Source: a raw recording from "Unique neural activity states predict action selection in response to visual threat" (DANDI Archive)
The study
The authors repeatedly show a looming visual object, a model of an approaching threat, to behaving adult Drosophila and record calcium signals across the brain by volumetric two-photon imaging. They ask how a visual threat changes brain-wide activity and how brain state relates to the fly's action.

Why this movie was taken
It is one of several flies recorded for this comparison. It is a continuous excerpt, not a trial average, and was not chosen for its content. The fly (5 days old, sex not recorded) expresses GCaMP6f, brighter when neural calcium rises. The view is the central brain with the optic lobes at either side. Left: fluorescence. Right: change from the clip mean (orange up, blue down, ±15%). Each frame averages 30 planes (150 µm depth), so regions are resolved but single cells are not. 160 frames, about 0.53 s apart (rate inferred), 0 to 84.57 s; 1.31 µm per pixel. Data are smoothed in time and space, with no motion or bleaching correction. Stimulus times and fly movements are not given. Mottling can be photon noise, paired orange and blue edges brain movement, and even change outside the brain stray screen light.

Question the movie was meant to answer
Does fluorescence change across the brain during this period, where and when, and can changes be told from movement or noise?

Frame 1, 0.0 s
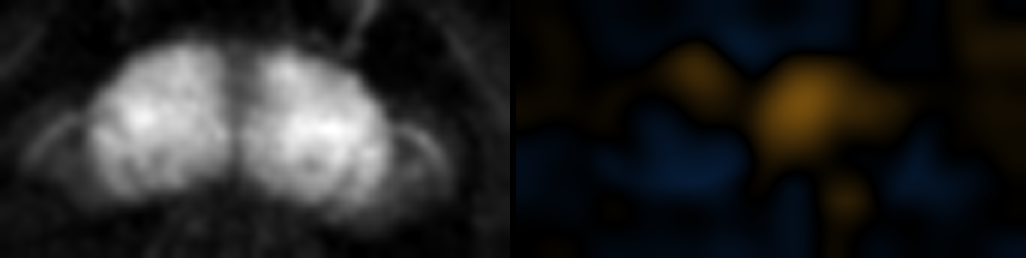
The central brain of an adult fly fills the view as two large masses of neuropil, the synapse-rich tissue where neurons exchange signals, separated at the midline and flanked by dimmer, curved optic-lobe edges. In other work, the optic lobes extract expanding edges from the retinal image, and looming-sensitive projection neurons such as LC4 and LPLC2 carry this to the central brain. There it reaches descending neurons that drive escape or freezing, while locomotion and arousal alter activity much more widely. The experiment asks how a visual threat shifts this brain-wide state. GCaMP6f reports calcium entering active neurons, but baseline brightness also depends on how much indicator and tissue lie in the 150 µm depth, so the brighter central brain need not be more active than the optic lobes.

At this moment the brain shows no uniform high or low state. One hemisphere carries a broad patch moderately above its clip mean near the midline, extending laterally; the other has a smaller raised patch and a lowered region beside it. This asymmetry could be regional ongoing activity, but neighbouring rises and falls could also come from a slight brain shift or smoothed noise. One frame cannot separate these, or link them to a stimulus.

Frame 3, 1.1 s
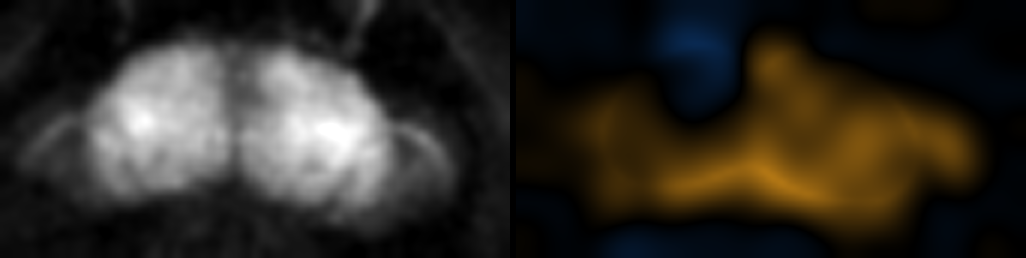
Calcium activity probably rises across much of the central brain within about a second, spreading beyond the patch already raised near the midline. By 0.5 s most of that hemisphere is above its clip mean. By 1.1 s the rise has strengthened, crosses the midline and includes tissue in the other hemisphere that started below its mean, as well as the adjoining optic-lobe edge on the first side. Recruitment of many regions at this speed suits GCaMP6f, which rises within hundreds of milliseconds. In other fly recordings, walking or arousal drives such widespread increases, and a looming stimulus could too, but nothing here identifies the trigger.

Movement may add to it: the strongest band follows one brain margin, while the opposite margin of the second hemisphere falls, as a small shift would produce. The rise through the interior of the first hemisphere is harder to explain by a sideways shift alone, though a shift in depth remains possible.

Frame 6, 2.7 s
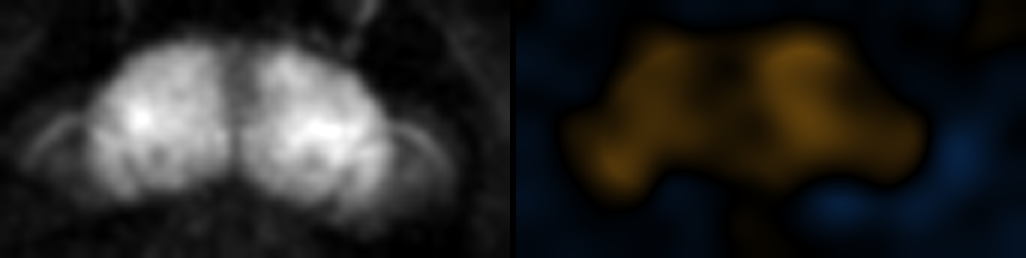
Activity evens out between the two halves of the central brain rather than simply subsiding. Little changes until 1.6 s; by 2.7 s the first hemisphere's interior has fallen from about 5.6% to 3.5% above its clip mean, while the second's has risen from about 1% to 3%, so the two sides look more alike and the interior as a whole stays raised by just over 3%. GCaMP6f can fall within several hundred milliseconds, and indicator decay cannot raise a signal, so the plateau probably reflects continued firing that is now shared by many neuropils, although temporal smoothing also stretches it. Arousal or locomotor drive would suit a bilateral plateau, but that is a guess.

The bright band along one brain margin fades together with the deficit at the opposite margin, which strengthens the view that a small shift contributed and then relaxed. The optic-lobe edge that had joined the rise drops below its mean, as does the nearby brain margin, so the earlier optic-lobe "recruitment" is weak evidence of visual activity. The raised interior is better evidence for calcium, though a depth shift could still contribute.

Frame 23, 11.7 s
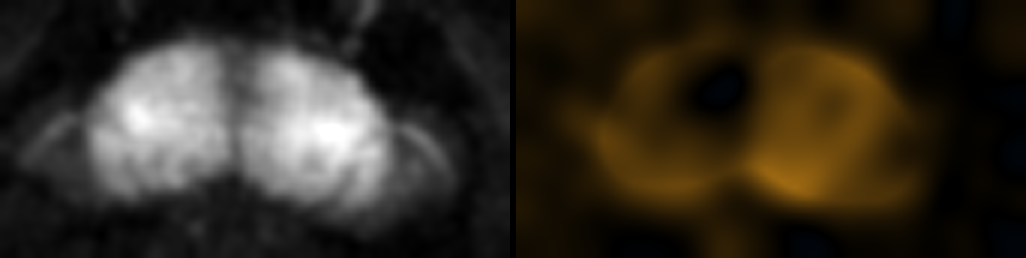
The brain does not hold a steady active state; its central neuropils fall back and then rise together twice. The earlier plateau breaks up by 4.3 s, so my suggestion of continued firing holds only briefly. At that point one long margin is raised in both hemispheres and the opposite margin lowered, a pattern better explained by brain movement than by calcium. From 6.9 to 8.5 s the interiors of both hemispheres rise together, by about 4% at 8.0 s, while the brain is displaced by only about half a micrometre, so shared calcium recruitment is plausible. It ends within a second or so, except in a patch beside the midline of the first hemisphere that is still about 5% up at 9.0 s. Local firing may outlast the shared rise there.

A second shared rise starts at 10.6 s along the margins and in the second hemisphere's lateral neuropil and optic-lobe edge. By 11.7 s most of both hemispheres are raised, more strongly in the first, while a small region near the midline of the other stays near its mean. Bleaching cannot produce this, and no deficit lines the opposite margin, so arousal or walking could be driving it. A depth shift remains possible; the faint brightening beyond the brain is far too small to explain it. The optic-lobe rise has mostly faded by 11.7 s, giving no lasting visual signature.

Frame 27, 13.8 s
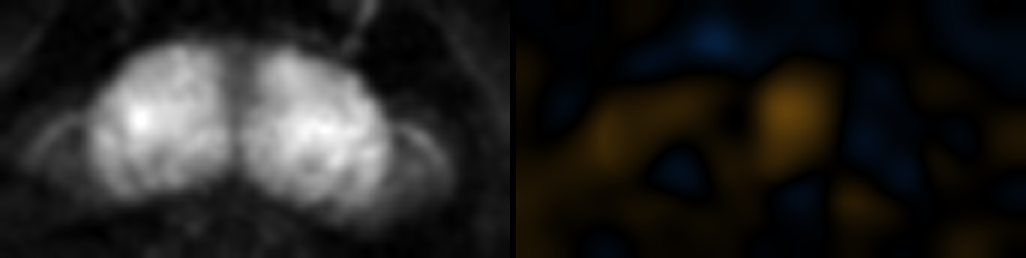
The shared rise across the central brain peaks and then ends, leaving activity that differs between regions. By 12.2 s the near-midline part of the second hemisphere that had stayed out has joined, and both hemispheres remain raised at 12.8 s. The signal fills the brain outline while most of the surroundings stay near their mean, so stray light now looks a weaker explanation; a depth shift is not excluded. Most of the signal is lost between 12.8 and 13.8 s, fast enough for GCaMP6f once firing drops, and far too fast for bleaching.

The decline is uneven. In the first hemisphere, lateral neuropil falls slightly below its mean, while a patch beside the midline, distinct since 12.2 s, fades more slowly in place, with a weaker band persisting opposite. Local firing probably outlasts the shared drive there, though smoothing prolongs it. The deficit along one long margin extends beyond the brain, so it probably reflects movement or background light. The optic lobes stay near their mean.

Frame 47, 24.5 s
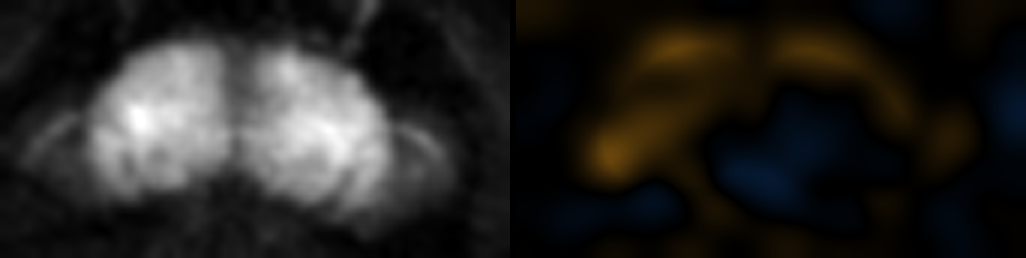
The central brain does not repeat its shared rise over these eleven seconds. Its global drive stays low, and most of the change looks like brain motion. The long margin that was lowered in both hemispheres at 13.8 s, and more so at 15.4 s, is raised at 20.7 s with a matching deficit along the opposite margin. This largely flips by 22.9 s and partly returns at 24.5 s. Neurons could not plausibly make calcium alternate along the tissue outline like this, whereas brain shifts of about 1 to 1.5 µm, as seen here, would; the fly's own movements may cause them.

The patch beside the midline in the first hemisphere is mostly gone by 15.4 s, so any local firing there outlasted the shared drive by only a second or two. A focus on the midline at 17.6 s, with lowered flanks, is brief and lies in dim tissue, where a small shift gives a large fractional change. The lowered interior of the first hemisphere at 24.5 s may be reduced activity, but one frame cannot establish it. Lateral neuropil and optic-lobe edges rise on both sides from 22.9 to 23.9 s, more strongly on the first side. Looming could produce so brief a lateral rise, but it comes as the margins reverse, so movement is at least as likely.

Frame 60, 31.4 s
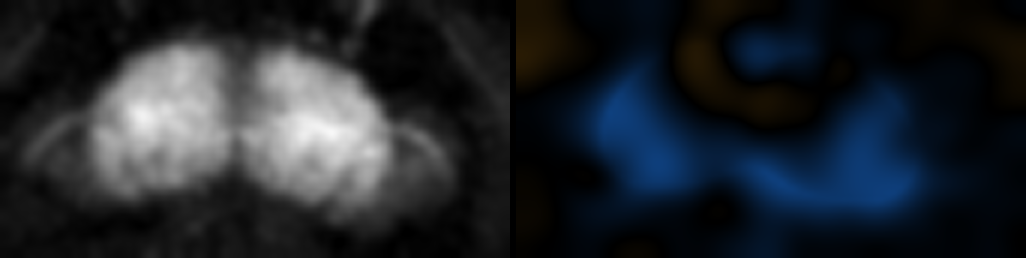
The central brain swings from a brief, modest shared rise to its clearest shared low so far. Until 26.6 s the long-margin pattern persists, and by 27.7 s it has flipped, so motion still dominates; the lowered interior of the first hemisphere, which I had thought might be reduced activity, has largely gone by then. The first hemisphere's lateral neuropil rises first, by about 7% at 28.7 s, and the second hemisphere follows at 29.3 to 29.8 s. Recruitment from one side to the other is possible, but from 29.3 s a deficit lines one margin and deepens, so movement probably contributes.

The low grows out of that deficit. By 30.8 s it covers the deep and lateral half of both hemispheres while the half nearer the opposite margin is still raised, as a shift would produce. By 31.4 s lateral and deeper neuropil on both sides is more than 5% below its mean, the raised half has mostly gone, and only tissue around the midline stays near or slightly above. So large and symmetrical a loss suits a drop in shared calcium drive, perhaps with less walking or arousal, but that is a guess: its start along a margin keeps movement, including in depth, equally open. It is too fast for bleaching. The optic lobes rise for about a second and a half around 28 s and then fall, giving no sustained signal.

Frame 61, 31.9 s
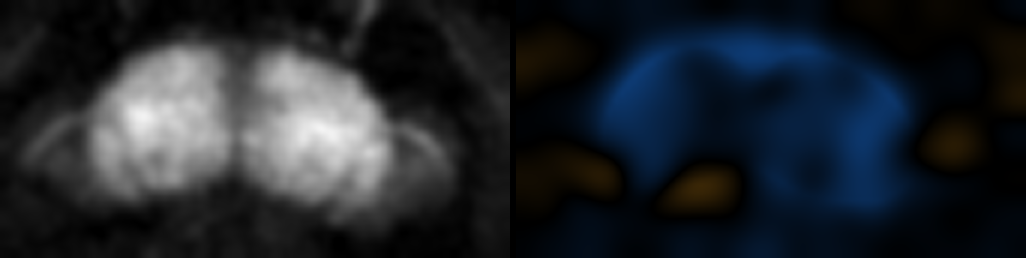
The central brain's low spreads and reaches its deepest average within half a second, although its shape changes. The brain as a whole is now about 3.5% below its clip mean, against 2.9% at 31.4 s. Medial neuropil of the first hemisphere, which had been near its mean, joins the low, and lateral neuropil there stays nearly 6% down. In the second hemisphere lateral neuropil is still clearly low, while medial neuropil is only slightly below its mean. A drop in shared calcium drive could spread like this.

The deficit also follows the long margin across both hemispheres, including midline tissue that was slightly raised, and a small raised patch lies at the opposite margin of the second hemisphere. The brain has moved by about 1.5 µm since 31.4 s, reversing its earlier displacement, perhaps as the fly moved. A sideways shift that small hardly alters the average of the whole interior, so reduced firing or an accompanying movement in depth must explain most of the loss, and the frames cannot separate these. Weak rises near both optic lobes are patchy, in dim tissue, and not yet evidence of a visual response.

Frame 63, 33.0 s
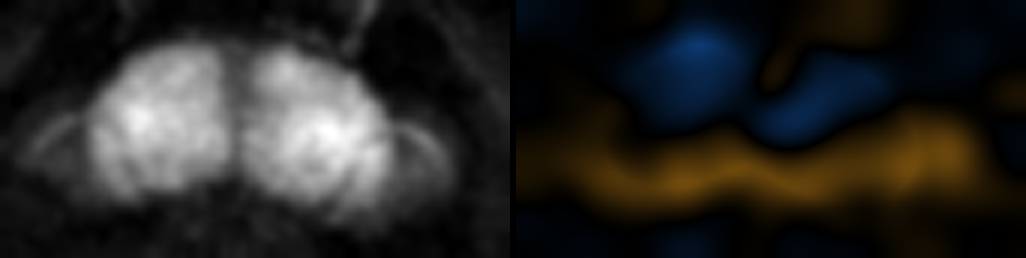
The central brain's low does not last: within about a second it splits into a raised half and a lowered half, so a sustained brain-wide drop in firing is now unlikely. By 32.4 s a raised band runs along the margin opposite the deficit, and by 33.0 s it crosses the midline and joins both hemispheres, including lateral neuropil of the first that had been among the lowest. Because the band ignores neuropil boundaries and pairs with a deficit, brain shift or tilt probably explains much of it.

Calcium may still contribute. The band is broad, and the remaining deficit retreats from the outline into one patch per hemisphere, which a simple sideways shift would not produce, though tilt in depth could. The weak rise in the first hemisphere's optic lobe persists and strengthens as it merges with the band, to about 8%, while the other optic lobe rises about half as much. An uneven visual response is possible, but its continuity with the band makes movement equally plausible.

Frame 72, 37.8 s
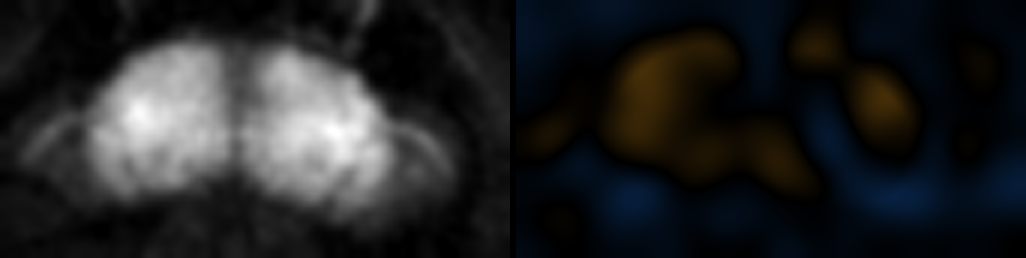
The first hemisphere loses signal in its deep and lateral neuropil, the strongest local fall so far, before the second hemisphere's interior rises. The raised band largely collapses by 34.0 s. By 35.1 s a patch near the midline is raised in each hemisphere, where tissue had been lowered, while the first hemisphere's lateral neuropil and adjoining optic lobe fall, to about 7% and 9% below their means by 35.6 s. The low lasts about two seconds, while the brain moves by a micrometre or less. A local drop in firing is possible, though tilt in depth could do the same. That optic lobe's rapid reversal, continuous with the margin, weakens the one-sided visual response I considered at 33.0 s.

By 36.2 s only the first hemisphere's patch remains, and the deficit spreads along the margin into the second. The second hemisphere's interior then rises within a second, strongest laterally at 37.2 s, and broadens toward the midline by 37.8 s, as the first's raised tissue shifts laterally and the deficit shrinks. Regional firing may be recovering, since this rise fills interior neuropil, but it is uneven and could also come from tilt. Neither optic lobe shows a sustained rise.

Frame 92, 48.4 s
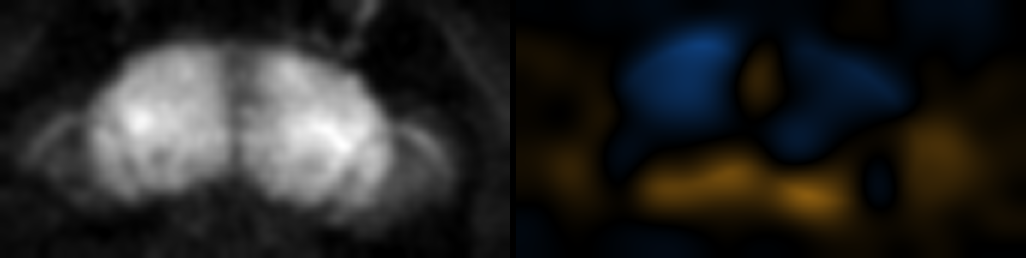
The central brain shows no lasting recovery of firing: the second hemisphere's interior rise is mostly gone by 39.4 s, which weakens my suggestion at 37.8 s. The first hemisphere's deeper and lateral neuropil is raised at 39.4 s, by about 6% laterally, but below its mean at 41.5 s, so any regional calcium rise there was short.

A mirror-symmetric pattern then appears and alternates. At 41.0 s a patch in the medial half of each hemisphere is raised within lowered surroundings; at 43.1 s the patches are lowered while surrounding tissue, out to the optic lobes, is raised; this is weaker at 44.7 s and reversed again from 45.7 to 46.8 s. Bilateral neuropils under a shared input could change together like this, and a sideways shift would not readily produce it. Yet the surround reverses too, including the brain's rim, so movement in depth is probably the simpler cause. By 48.4 s opposite long margins again carry opposite signs, favouring shift or tilt. The optic lobes change with the rim, giving no independent visual signature.

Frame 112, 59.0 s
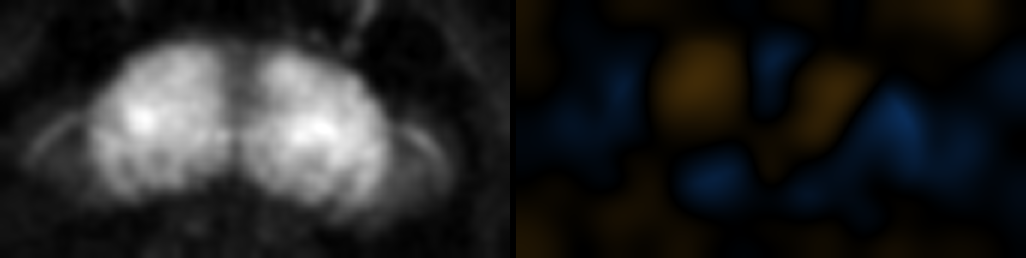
The first hemisphere produces the best candidate for local activity in some time, and then a low that spreads toward the other side. First, movement dominates: the long-margin pattern reverses by 50.0 s, and by 52.1 s a thin raised rim traces both hemispheres opposite a deficit, as a small shift would produce. From 52.7 s a compact focus rises in the first hemisphere's lateral interior and reaches about 7% at 53.2 to 53.7 s, when the margin pattern is nearly gone and there is no deficit beside it or counterpart opposite. Local firing could do this. Looming-sensitive visual neurons end in optic glomeruli of the ventrolateral brain in other work (PMC5293491), and in other flies of this study averaged looms brighten lateral neuropil for about a second, so a visual response is possible. No stimulus time can test it, the depth average cannot identify the region, and bright tissue moving in depth could mimic it.

By 55.3 s the same area is below its mean, and from 55.8 to 56.9 s the low fills the first hemisphere, more than 4% down at its deepest, and reaches medial neuropil of the second. It comes with little sideways displacement, so reduced calcium or a depth shift could cause it. Margin pairing returns at 57.4 s, then gives way to weak bilateral patches like those at 50.0 s. The optic lobes mostly follow the adjoining margins.

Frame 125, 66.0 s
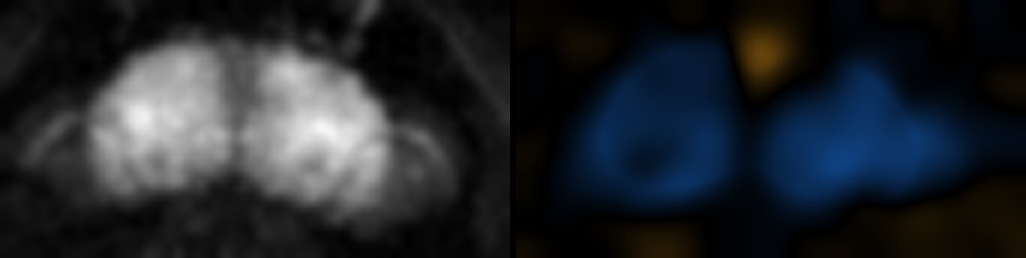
The central brain ends this interval in its broadest and deepest low so far, probably a drop in shared calcium drive. At 63.8 s the second hemisphere is still raised along its margin; by 64.9 s lateral and deeper neuropil on both sides are below their means, and by 66.0 s the loss fills both interiors, nearly 5% down on average, and reaches the first hemisphere's optic lobe. Unlike the low near 32 s, it deepens steadily while the brain stays within about 0.3 µm of its usual position, and it has no broad raised margin opposite; only a small patch in dim midline tissue rises. Bleaching is too slow to cause this, but a depth shift could. Less walking or arousal is a guess.

Earlier, both optic lobes rise at 61.2 s, and the first hemisphere's reaches about 10% at 61.7 s, while neuropil flanking the midline is lowered. A bilateral visual response is possible. Tissue outside the brain brightens too, but too little to explain the first side, whereas a raised rim around a lowered interior by 62.8 s makes movement in depth at least as likely. The rise is mostly gone by 63.8 s.

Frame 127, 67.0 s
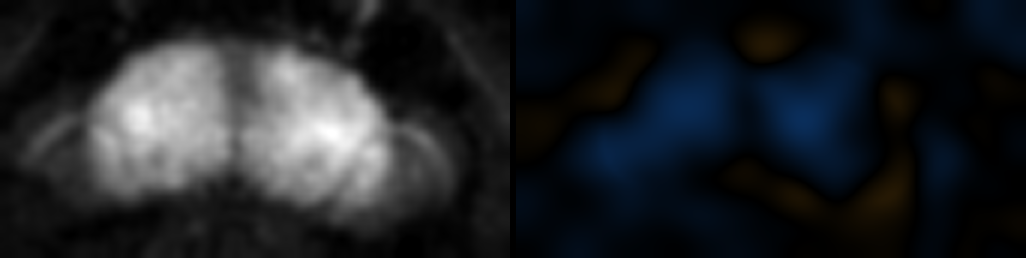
The central brain starts to emerge from its shared low, and it recovers unevenly. At 66.5 s both interiors are still about 5% below their clip means, no shallower than before, which keeps the shared low going for over a second and a half and fits a drop in calcium drive better than a momentary jerk, although temporal smoothing stretches it. By 67.0 s the first hemisphere's lateral neuropil has climbed most of the way back, with parts slightly above their mean. A reduced patch persists on each side of the midline, extending laterally in the second hemisphere, which is still about 4% down.

Medial neuropils may regain firing later than lateral ones, probably because they have different inputs. But weak raised strips now follow parts of the brain's margins around a lowered interior, much as at 43.1 and 62.8 s, so movement in depth could shape this contrast. The optic lobe beside the recovering neuropil stays low, so vision is not an evident cause of the recovery.

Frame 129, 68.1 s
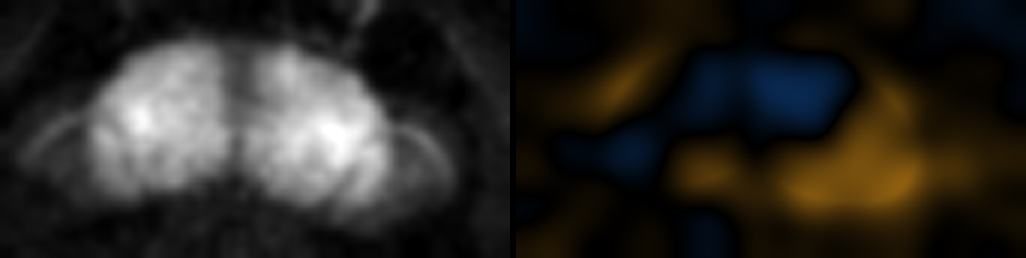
The central brain's recovery becomes a one-sided rise, probably part returning calcium activity and part movement. In the hemisphere already recovering, lateral neuropil climbs above its clip mean by 67.5 s. By 68.1 s the rise strengthens to about 5% and fills much of the deep and lateral interior, with a weaker extension across the midline into the other hemisphere. This speed suits GCaMP6f, and the bright lateral neuropil also looks brighter in raw fluorescence, so more than a thin edge is changing.

The medial patch in the same hemisphere stays low, while its counterpart shrinks and breaks up. That fits my suggestion that medial neuropils recover later, but a raised deep side opposite a lowered medial one could also be tilt. A plain sideways shift fits less well, because the far hemisphere's outer margin rises too. The optic lobe that had been low rises by about as much as its neighbouring neuropil and together with it, not before it, and the brightening extends beyond it, so a visual trigger remains unsupported.

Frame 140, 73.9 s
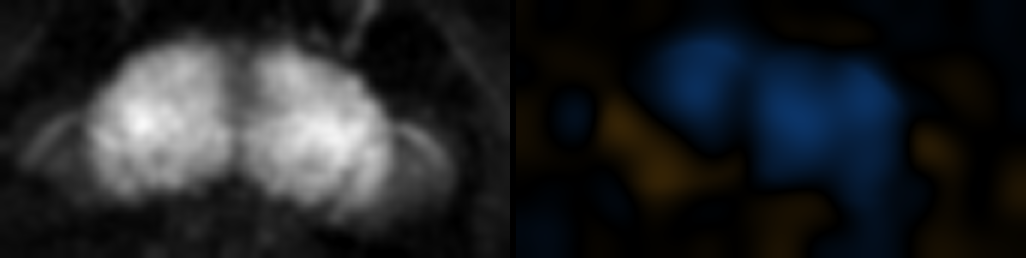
The central brain's recovery fails within about three seconds, and it slides into a prolonged, mainly one-sided low. The first hemisphere's lateral rise peaks at about 6% at 68.6 s; at 69.1 s it contracts to deep lateral neuropil while the second hemisphere's lateral neuropil rises weakly, and by 70.2 s only remnants survive. Most medial neuropil regains its mean by 69.1 s, later than lateral neuropil, but a patch near the midline stays low, so my account of late medial recovery has only weak support. From 71.3 s the first hemisphere is 3 to 5% below its mean and stays there through 73.9 s, while the second is only about 1 to 2% low. Weaker calcium drive could cause this, but the asymmetry fits a shared drive less well than the low at 66 s did.

At 71.3 and 71.8 s no strong raised margin offsets the loss, so a sideways shift explains it poorly, though a depth change could. Bleaching may bias late frames downward but cannot cause so quick a reversal. By 72.9 s the second hemisphere's lateral neuropil is partly raised, and by 73.9 s a raised strip there lies opposite the deficit, so tilt again contributes. The optic lobes show no lasting response.

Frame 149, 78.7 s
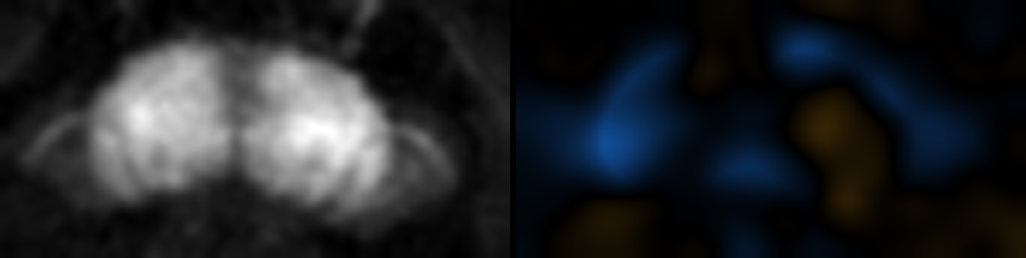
The central brain's low becomes shared again, then lifts on one side only. From 73.9 to 77.1 s both interiors are below their means together, deepest at 76.1 s, when they average about 4% down. At 75.5 s the low fills both hemispheres, including the lateral neuropil that had been raised, and spares only a small area near the midline. Reduced calcium drive could do this, perhaps during low arousal or little walking. The first hemisphere regains its mean by 78.2 s, with lateral neuropil leading, while the second stays about 2% low, so the recovery is not shared.

Movement probably takes a large part. Tissue around the brain brightens faintly, the neuropil's fine texture sharpens from 75.5 to 77.1 s, as a change in depth or focus would produce, and at 76.6 and 77.1 s a raised rim flanks both lowered interiors. By 78.7 s the medial interiors are near their means, with the first hemisphere's partly raised, while the lateral margins are lowered. This inside-out reversal suits a depth shift, so both the low and its recovery are weaker evidence of changed firing than the low at 66 s. Slow dimming may deepen the low but cannot make it recover. The optic lobes follow the rim, giving no separate visual response.

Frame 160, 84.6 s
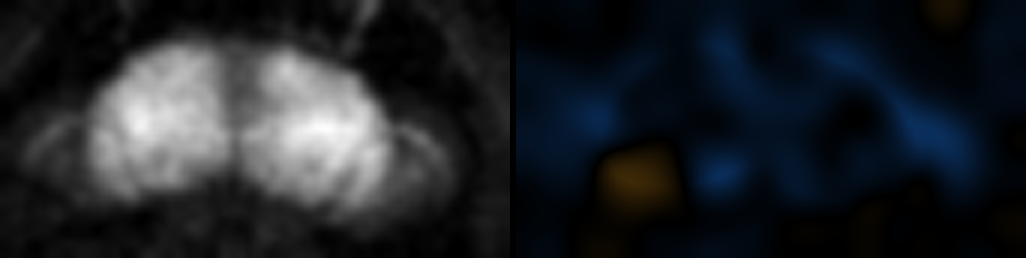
The central brain falls back into a shared low and then drifts toward its mean, so the first hemisphere's recovery at 78.7 s was only a pause. By 79.8 s the loss joins lateral neuropils of both hemispheres across the midline, and by 80.8 s it fills both interiors, about 3% down. A dip in shared calcium drive would do this, but as a shared low it lasts little more than a second and a depth shift could mimic it. From 81.9 to 82.4 s a raised band crosses both hemispheres opposite a lowered long margin, with the brain displaced by over a micrometre, so shift or tilt probably dominates. It breaks up by 83.5 s, leaving one raised patch in weakly lowered tissue at 84.6 s.

The brain's average fluorescence in the last quarter of the recording is about 3% below that in the first, so bleaching or another slow change exaggerates the late lows, though not their quick reversals. Overall, the shared rise around 12 s and the low near 66 s remain the best candidates for brain-wide calcium change, perhaps reflecting arousal or walking, because the brain hardly moved sideways during either. The lows near 32 and 76 s are less secure. The lateral rises beside the optic lobes are brief and cannot be tied to vision, and most other changes cannot be separated from movement.

